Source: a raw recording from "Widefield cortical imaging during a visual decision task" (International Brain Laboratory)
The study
Live widefield calcium imaging of the dorsal cortex in head-fixed mice that turn a wheel to report the side of a grating. This is one of several such recordings, covering different mice and days; it was not chosen for what it shows and may be uneventful.

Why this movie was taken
To record cortical fluorescence during task trials. Left panel: fluorescence under 470 nm light. Right panel: change from the excerpt's mean (mid-grey none, white +6%, black -6%), not corrected for blood flow, so changes may not be purely calcium. One contrast for the whole movie, specific to it. 417 frames, 0 to 40.0 s (about 0.1 s apart). Scale, orientation and mouse line are not recorded; the indicator is not named. Grating onset, side, contrast, outcome: 1.1 s left 12.5%, reward 1.3; 5.9 left 12.5%, reward 6.2; 9.6 left 25%, reward 9.9; 12.8 right 0%, error 13.4; 17.1 left 0%, reward 17.3; 22.1 right 12.5%, reward 22.4; 25.6 right 6.25%, error 25.9; 29.4 right 12.5%, reward 29.8; 34.0 right 0%, reward 34.7; 37.8 right 12.5%, reward 38.1. At 0% no grating is visible.

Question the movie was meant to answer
Does cortical fluorescence change over the excerpt, where and when, and is any change related in time to gratings, rewards or errors?

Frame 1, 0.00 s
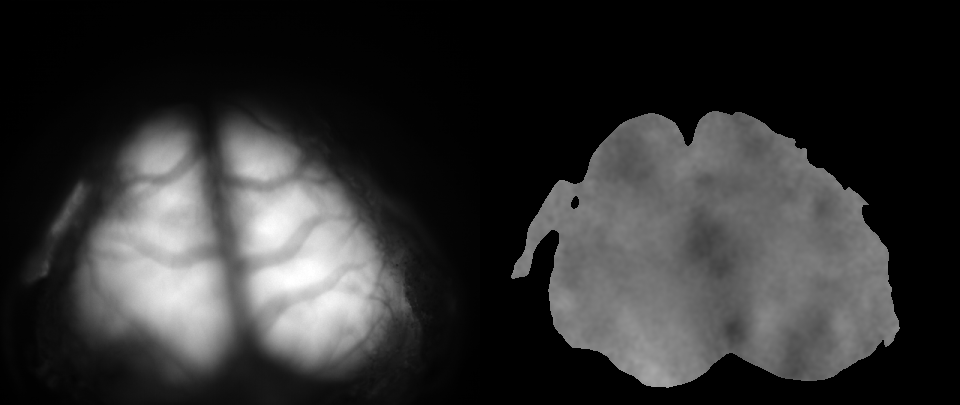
The dorsal cortex of an awake mouse is being imaged through its two hemispheres, separated by the midline, where the superior sagittal sinus runs. The narrower end is probably frontal and the broad end posterior, which would put motor areas at the front, somatosensory areas laterally, retrosplenial cortex beside the posterior midline and visual cortex further out. The indicator, which is unnamed, brightens when calcium enters active neurons, so each patch sums many cells, including their dendrites and axons. Haemoglobin absorbs the light, making the sinus and branching surface veins dark; changes in blood volume can therefore alter the signal too, usually more slowly than calcium.

The task links vision to wheel movement and then reward or error. In other mice, a grating excites the opposite visual cortex, while movement and licking engage much of the dorsal cortex.

Here the first grating is still 1.1 s away. The cortex sits slightly below its excerpt average, without a strong focal response. The lowest signal lies along the midline, with weaker dips frontally and in one posterior hemisphere; the opposite posterior cortex is nearer average. This suggests a quiet, mildly uneven state between trials, though the midline dips may partly reflect blood in the sinus.

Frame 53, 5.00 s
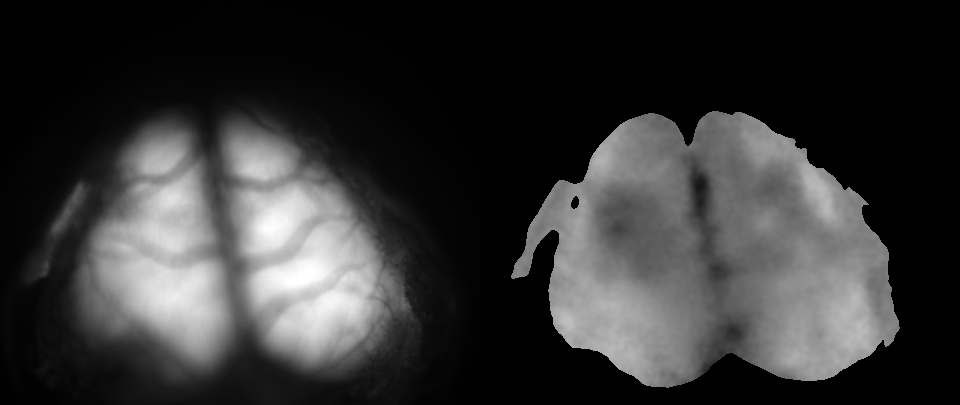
The cortex passes through several brief, regional states, and the first trial brings one of the sharpest transitions between them. The deepest dip, beyond 6% below average, covers the posterior midline at 0.87 s and spreads into the posterior cortex that was already lower at the start. It precedes the 1.1 s grating, so the stimulus cannot have caused it. Its midline part is gone by about 1.1 s and its lateral part by about 1.9 s; quietening neurons or a pulse of absorbing blood could explain it.

At 1.35 s, about 0.25 s after the grating and close to reward, the sinus jumps from beyond -6% to about +5% frontally. In the same step frontolateral cortex leaves a low of 2 to 3% on both sides, and the patch in one hemisphere reaches +2.5% by 1.63 s. In other mice, widespread bilateral activity begins 150 to 200 ms after a grating and precedes the wheel turn at about 230 ms (PMC8324299), so sensorimotor drive fits, but one trial cannot separate turn, go tone and reward. No clear one-sided visual brightening appears. Lateral cortex of the other hemisphere brightens at 2.5 to 3.4 s. By 5.0 s posterior cortex is up on both sides, while lateral cortex dips where the patch had been.

The midline swings dark, bright and dark along the sinus while surface veins keep their place, fitting changing blood in the sinus better than neuronal firing or a sideways slip of the brain.

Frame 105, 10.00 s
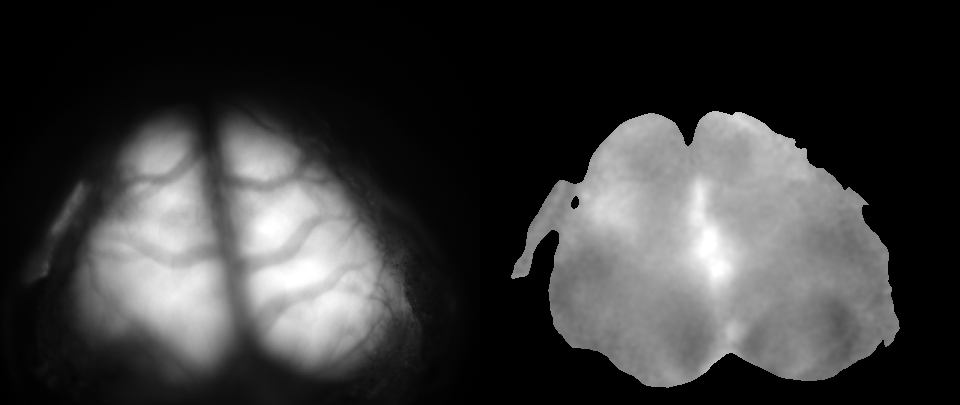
The cortex repeats one sequence around two rewarded trials, which links this activity more closely to the task than the first trial could. By each grating, at 5.9 and 9.6 s, frontolateral cortex has sunk to about 1.5 to 3% below average on both sides. Patches beside the posterior midline, probably retrosplenial, have risen instead, to nearly +4% in one hemisphere at 9.62 s. Within 0.25 s of each grating, at 6.15 and 9.81 s, both frontolateral sites turn sharply upward. This is slightly before the rewards at 6.2 and 9.9 s, so reward cannot start the change. The standard task makes the mouse hold the wheel still before onset and plays a 100 ms tone with the grating (PMC12408349), so the released wheel turn or the tone is a likelier trigger, though neither is recorded here. One hemisphere's patch goes higher, to about +3.5% at 6.35 s and +3.8% at 10.00 s. Neither grating brings a clear one-sided visual response.

Between trials the pattern reverses: at 7.50 s posterior and lateral cortex is up and central cortex down. A brief posterior midline dip follows at 8.08 s, and most of the cortex is low by 8.37 s.

The midline jumps from dark to bright in the same steps, at 6.15 and 9.81 s. It follows the sinus, so displaced blood is likely, but at 9.81 s it spreads over adjacent medial cortex, which may therefore contribute.

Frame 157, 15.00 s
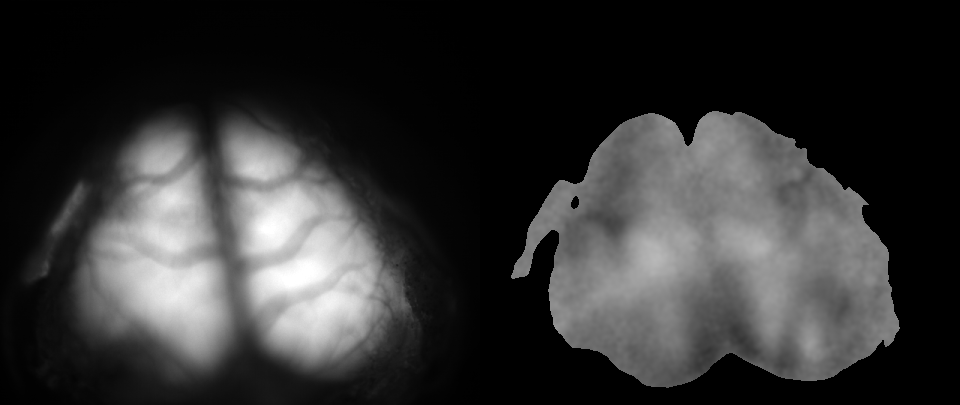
The cortex makes its largest response so far around an error on a trial with no visible grating, so this activity needs neither a visual stimulus nor reward. The earlier rewarded response has mostly faded by 10.87 s, and frontal and midline cortex is low again at 12.50 s. One hemisphere's posterior cortex, already rising as the trial starts, reaches about +4% at 12.98 s although no grating is shown. At 13.08 s, about 0.3 s after trial onset and 0.3 s before the error, frontolateral cortex rises on both sides, so this cannot be a reaction to the outcome. Sensorimotor neurons driven by the wheel turn are the likelier source. The timing matches the rewarded trials, which makes a common trigger, such as the turn or the go tone, likely.

The frontolateral patches then exceed +5% and stay high until about 14.3 s, longer than after the rewards, and by 14.13 s most of the cortex is brighter. Error feedback, arousal or continued movement could prolong them; one error cannot separate these.

The sinus brightens in the same step as frontolateral cortex, then swings by more than 11% between successive frames while the frontolateral signal climbs smoothly. That separates a vascular midline signal from probable calcium in cortex. By 15.00 s lateral frontal and posterior midline cortex has dipped, while paired central patches stay modestly raised.

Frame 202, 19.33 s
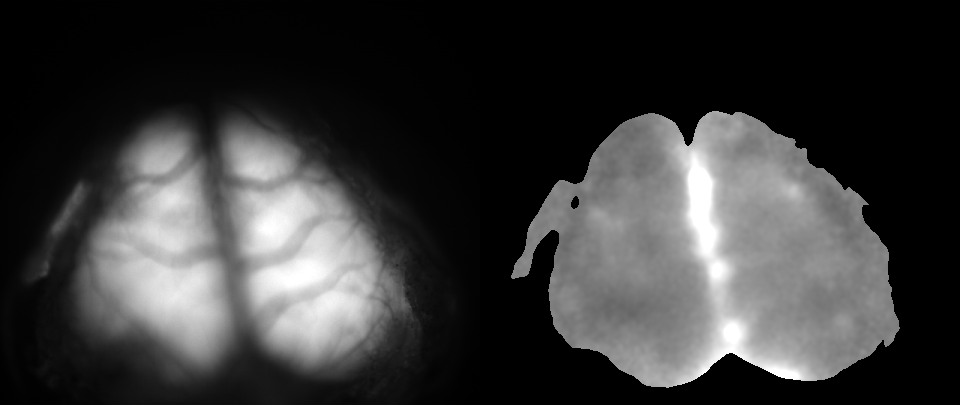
The cortex repeats the trial sequence around another reward without a visible grating, so the pattern again needs no visual stimulus. Well before the trial, at 15.96 s, a dip beyond -6% covers the posterior end of the sinus and adjoining cortex on both sides for about 0.2 s. At 17.12 s, essentially at trial onset, paired central-frontal areas are low and posterior cortex is modestly raised. At 17.31 s, 0.2 s after onset and too close to reward to be a response to it, both frontolateral sites start upward. By 17.88 s one patch is about 3% above average and posterior cortex is lower, probably reflecting sensorimotor activity from wheel turning or licking. A small lateral patch beside a central dip at 18.65 s suggests that activity becomes more local, and by 19.33 s most of the cortex is near average.

The midline behaves differently. It darkens from 15.77 s, falls beyond -6% frontally before the trial, steps to beyond +6% at 17.31 s and is bright again at 19.33 s, when the neighbouring cortex is nearly flat. That separation, with brightening also along the posterior edge, favours less absorbing blood in the sinus. In mice with activity-independent GFP, fluorescence also rises at locomotion onset, consistent with vasoconstriction (PMC12119086). This weakens my earlier suggestion of medial cortical activity.

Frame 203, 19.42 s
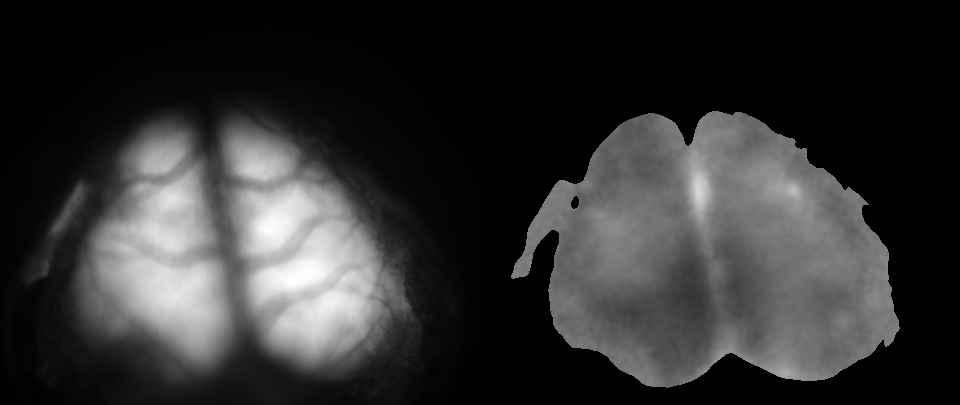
The sinus loses most of its brightening within about 0.1 s, which supports a vascular origin. From beyond +6% at 19.33 s, its posterior part falls to slightly below average and only a modest frontal streak remains, while the bright posterior rim fades too. In one test, fast calcium indicators took 0.14 to 0.28 s to lose half their signal (PMC10060165), so a brief return of absorbing blood, perhaps from a body movement, fits better than neurons falling silent. Surface veins stay where they were, so the brain does not slip sideways; movement toward or away from the camera cannot be excluded.

Cortex on both sides of the posterior midline, probably retrosplenial, darkens at the same time, more widely in one hemisphere. This broad, paired dip does not follow the sinus, so reduced local activity is possible, but its timing suggests that at least part comes from the same disturbance. A small frontolateral patch in the other hemisphere stands out slightly more, perhaps local sensorimotor activity.

This is 2.1 s after reward and well before the next grating, so no listed event explains the abrupt change.

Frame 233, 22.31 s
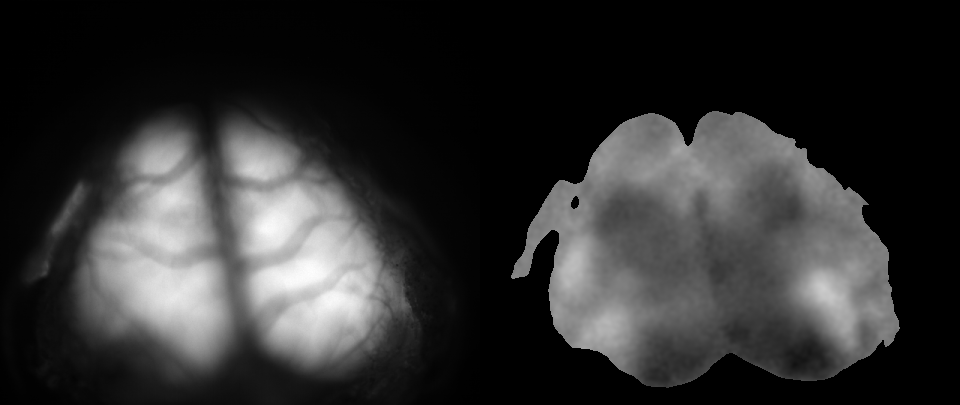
The cortex passes from a focal, probably somatosensory state into a posterior pattern that begins before the next grating. At 20.38 s a round central patch lights up in one hemisphere, with a much weaker counterpart across the midline, and it is still bright at 20.87 s, about 3.5 s after reward. Neurons representing a limb or the trunk, engaged by a spontaneous movement, could explain it. Meanwhile the sinus swings from bright to dark, strengthening the case that its signal is vascular.

By 21.35 s the patch has faded, paired frontal-central areas are low, and posterior cortex of the opposite hemisphere dips deeply, perhaps from local suppression or added blood. Patches beside the posterior midline, probably retrosplenial, rise on both sides by 22.02 s, as they did before earlier trials, then fade at 22.21 s as the frontal sinus plunges beyond -6%. Frontolateral cortex is then 3 to 4% below average.

A brighter patch beside the deep dip is visible at 21.83 s and reaches about +3% by 22.12 s, essentially at onset. It stays level at 22.31 s, about 0.2 s after the grating, so the grating neither starts nor clearly boosts it. The other hemisphere's posterolateral cortex rises at 22.31 s, but the sinus and frontolateral cortex start upward in the same step, and orientation is unrecorded, so this cannot be called a contralateral visual response.

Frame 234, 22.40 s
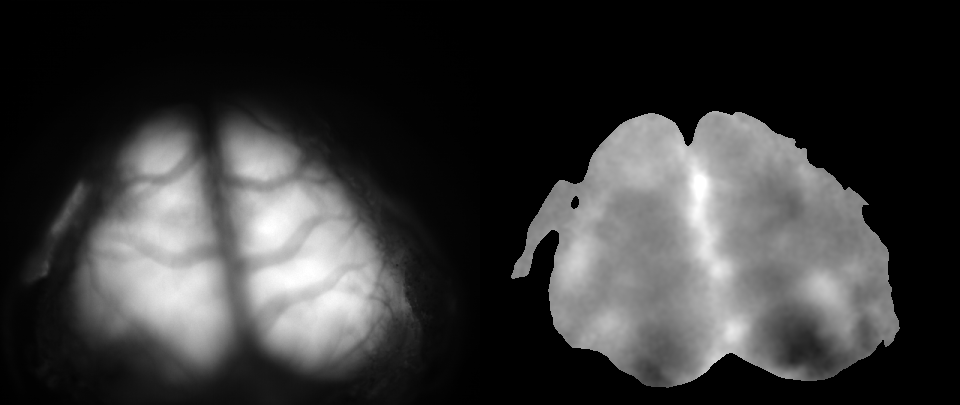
The sinus completes a reversal that began in the previous frame, going frontally from beyond -6% at 22.21 s to beyond +6% now, a swing of more than 12% in about 0.2 s. Brightening follows the midline vessel symmetrically, with separate bright spots further back, perhaps where veins join it. Surface veins do not shift sideways, so a sudden loss of absorbing blood explains it better than firing or lateral brain movement. It coincides with reward, too closely to be a response to it.

A similar step came 0.2 to 0.3 s after each of the five earlier trial onsets, with left and absent gratings, before or at reward and before an error. The wheel turn, bracing, or the go tone of the standard task is therefore a likelier trigger than the grating's side, its contrast or the outcome, though none is recorded here.

Frontolateral cortex rises with it, from -3.8% at 22.21 s to +1% in one hemisphere and less in the other, and central cortex returns to near average on both sides. Sensorimotor neurons probably contribute, but the shared timing means some of this may be the same vascular change.

The bright posterior patches keep nearly the same level while cortex around them brightens, and the deep posterior dip persists. About 0.3 s after the grating, that gives no support for a growing visual response.

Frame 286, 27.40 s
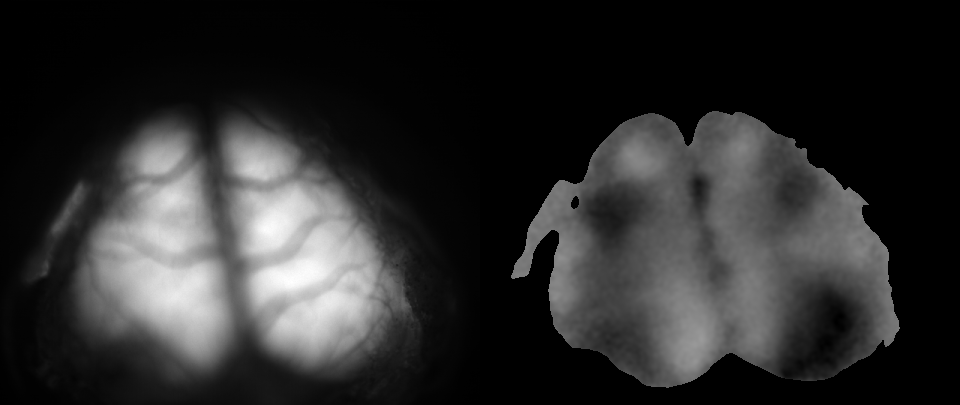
The cortex again moves from frontolateral to posterior activity and back, this time ending in an error. After reward, one hemisphere's frontolateral patch climbs to nearly +6% by 22.7 s and is still bright at 23.27 s, probably through sensorimotor neurons engaged by movement or licking. It is gone by 24.04 s, and posterolateral cortex rises on both sides, wanes near 24.6 s and is up again at 24.90 s. About 0.2 s after the 25.6 s grating a focal posterior spot stands out in one hemisphere; a visual contribution is possible, but that area was already bright.

At 25.87 s, 0.3 s after the grating and essentially as the error is registered, the sinus jumps from about -5% to +6% and frontolateral cortex starts to rise on both sides. Rewarded trials show the same step at the same delay, so the outcome cannot be its cause. The patches reach 4 to 5% in both hemispheres, one at 26.15 s and the other at 26.54 s, while posterior cortex falls to near or below average. This is more local than at 14.13 s, so widespread brightening is not a consistent consequence of errors.

By 27.40 s both patches have become dips, and the posterior dip seen around 22 s returns, wide and deep, where cortex was bright at 25.77 s. Dips following activity at the same sites could reflect inflowing blood absorbing light, or neuronal suppression; uncorrected signal cannot separate them.

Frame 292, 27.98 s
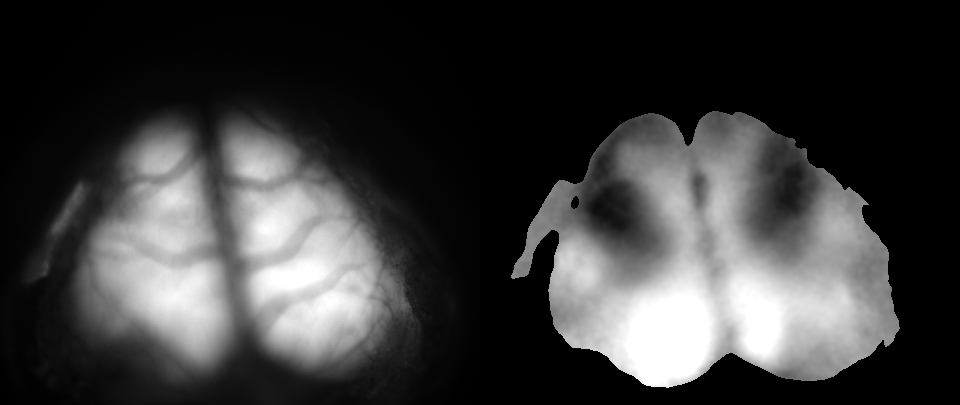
Posterior medial cortex switches on in both hemispheres, probably through near-synchronous activity in retrosplenial and adjoining medial visual areas. The deep posterior dip lifts first, from 27.50 to 27.79 s. Patches beside the midline then rise steeply, one hemisphere leading, and both exceed +6% by 27.98 s. The sinus stays darker than its neighbours, so this is unlike the earlier midline flips and fits calcium better than a brain shift. The dip's recovery within about 0.4 s also makes slow blood inflow a less likely sole cause, favouring a neuronal contribution.

Frontolateral cortex moves the other way, its paired dips deepening and spreading inward, perhaps because sensorimotor areas quieten as posterior ones engage.

No listed event coincides: the error was 2 s earlier and the next grating is 1.4 s away. In the standard version of this task, however, the grating disappears about 2 s after an error, so its offset might contribute; spontaneous activity or a change in arousal remains possible.

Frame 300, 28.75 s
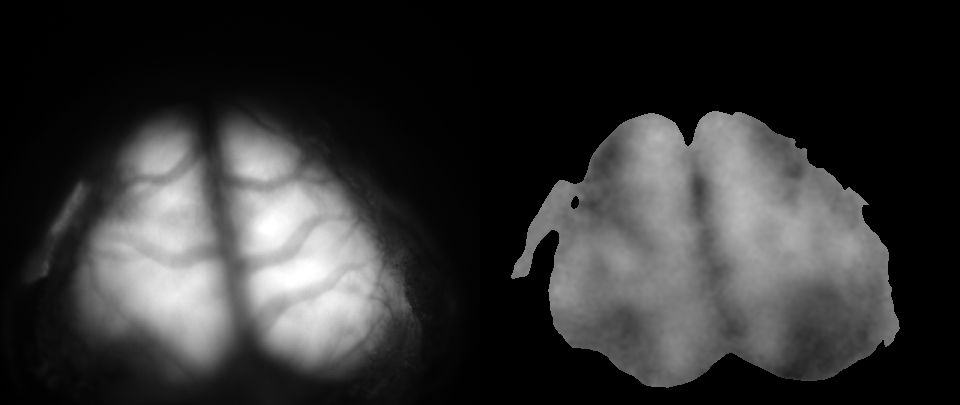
The cortex passes its posterior activity outward, as a brief medial-to-lateral sequence of peaks. Beside the already bright posterior midline, posterolateral cortex of one hemisphere, probably visual, exceeds +6% at 28.08 s, along with a smaller lateral patch. By 28.27 s posterior cortex is fading and lateral patches, perhaps whisker or other somatosensory areas, peak near +6% in both hemispheres; they last to about 28.56 s and have largely faded by 28.75 s. Neighbouring areas activating in turn, through corticocortical or thalamic input, would fit. Part of the general fall at 28.37 s may be added blood, since the frontal sinus darkens beyond -6% too.

At 28.56 s a second surge lights medial cortex on both sides, from frontal areas to the posterior midline, where signal returns to between +3 and +5%. The sinus swings from -6% to about +5% with it and no longer stands out from its neighbours. Medial neurons and displaced blood may both contribute. The surge is subsiding by 28.65 s.

The frontolateral dips mostly fill in, while posterolateral cortex falls below average from about 28.5 s, most deeply where it had just been bright. Neuronal suppression or inflowing blood could explain that after-dip.

This ends before the 29.4 s grating. A grating offset near 27.9 s, which I suggested earlier, cannot have started the episode, because the posterior recovery was already under way.

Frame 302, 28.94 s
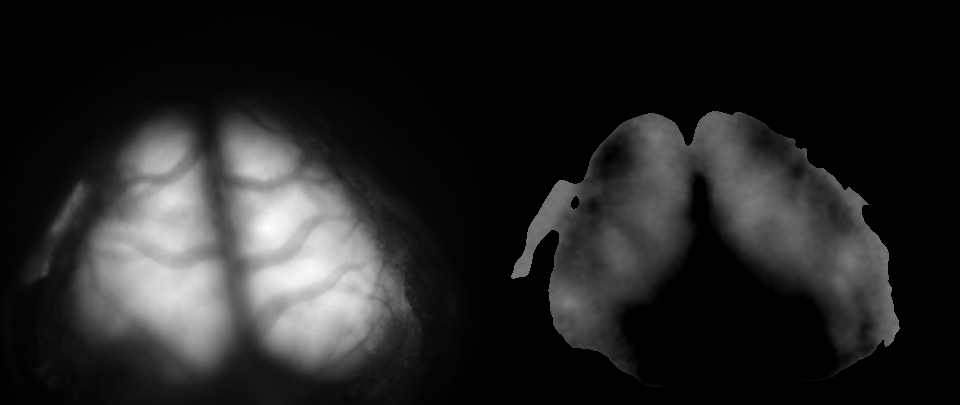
Posterior cortex completes a steep loss of signal in both hemispheres, probably through absorbing blood and perhaps quietening neurons together. Cortex beside the posterior midline falls from about -0.5% to beyond -6% in two frames, continuing a slide from its medial surge at 28.56 s. At 28.85 s the sinus is already near -6% and the posterolateral after-dip is deepening. By 28.94 s these merge into a smooth-edged wedge beyond -6% that crosses the midline, surface veins and several probable cortical areas. A slide spread over about 0.4 s is slow enough for calcium to decay after the surge, so retrosplenial and visual neurons falling silent could contribute. The sinus contains no neurons and darkens with them, so blood swelling the posterior sinus and veins during bracing would explain the shared outline. Surface veins do not shift sideways, which argues against a slip of the brain, although tilt cannot be excluded.

Lateral and central cortex is relatively spared, though it dims too, and the frontolateral dips deepen again, so some quietening of sensorimotor neurons may be added.

The grating is still about 0.45 s away, so it cannot be the cause. Smaller posterior dips came at 0.87, 8.08 and 15.96 s. The one at 0.87 s preceded a grating as closely as this one, but the others did not. A recurring body movement or brain state is plausible, though neither is visible.

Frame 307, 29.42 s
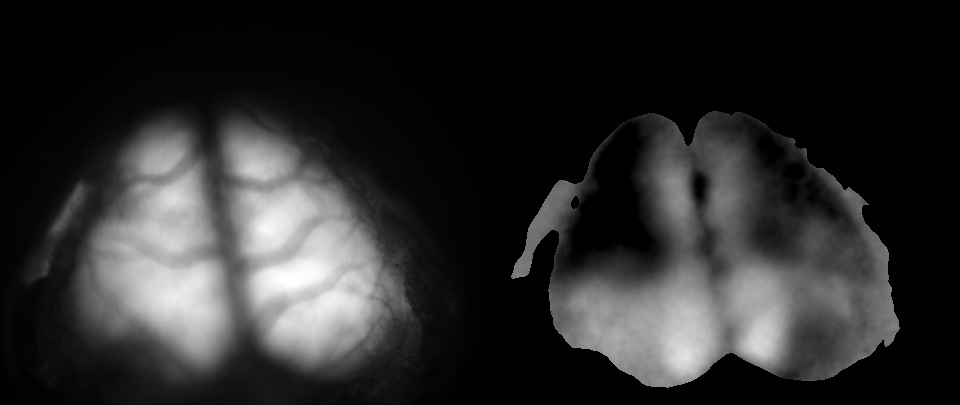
The cortex settles into the pre-grating pattern seen in earlier trials, with sensorimotor areas low and posterior areas engaged. The posterior wedge shrinks by 29.04 s and has largely gone along the midline by 29.13 s, leaving the posterolateral dips; so rapid a recovery fits blood draining away or neurons firing again, and the two cannot be separated.

Patches on both sides of the posterior midline, probably retrosplenial and medial visual cortex, then climb from about 29.2 s and steepen at 29.42 s. The sinus between them stays dark, which favours calcium, although the last step also lifts medial frontal cortex and may be partly vascular. One hemisphere's posterolateral cortex lags.

Frontolateral cortex falls as posterior cortex rises, beyond -6% across a wide area in one hemisphere and less in the other. In the standard task the grating appears only after the wheel has been held still for 0.4 to 0.7 s (PMC12408349), so quiet motor neurons would fit these repeated dips. In another task, orofacial sensorimotor cortex is actively suppressed while mice withhold licking (PMC8285666), so the dip may be more than an absence of movement. The rise began before the 29.4 s grating, and 29.42 s is too soon for a visual response.

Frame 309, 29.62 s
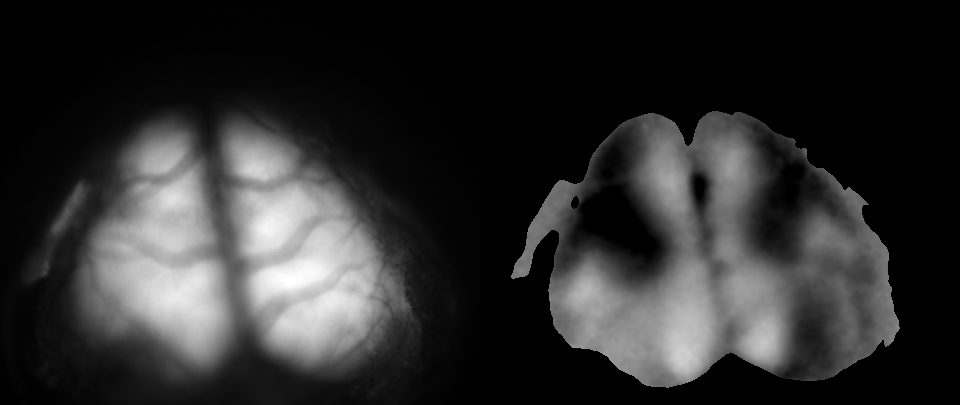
Frontal cortex starts to leave its pre-grating low about 0.2 s after the grating and 0.2 s before reward, probably as premotor and motor neurons drive the wheel turn. At 29.52 s the frontolateral dips are still wide or slightly deeper. By 29.62 s medial frontal cortex brightens on both sides, and the front of the deeper dip fills in. The dips persist further back, so any recruitment is partial: the more central sensorimotor cortex remains low. The frontal sinus stays dark, unlike the earlier midline flips, which favours calcium, though a brief general dimming at 29.52 s exaggerates the rebound.

Lateral patches also rise in both hemispheres, more strongly and further back on the side with the deeper dip. They could be whisker or other somatosensory areas. A visual contribution is possible on the stronger side, but that area was already raised before the grating could act. The opposite posterolateral cortex stays low, and the bright posterior medial patches weaken, so no clear grating response stands out.

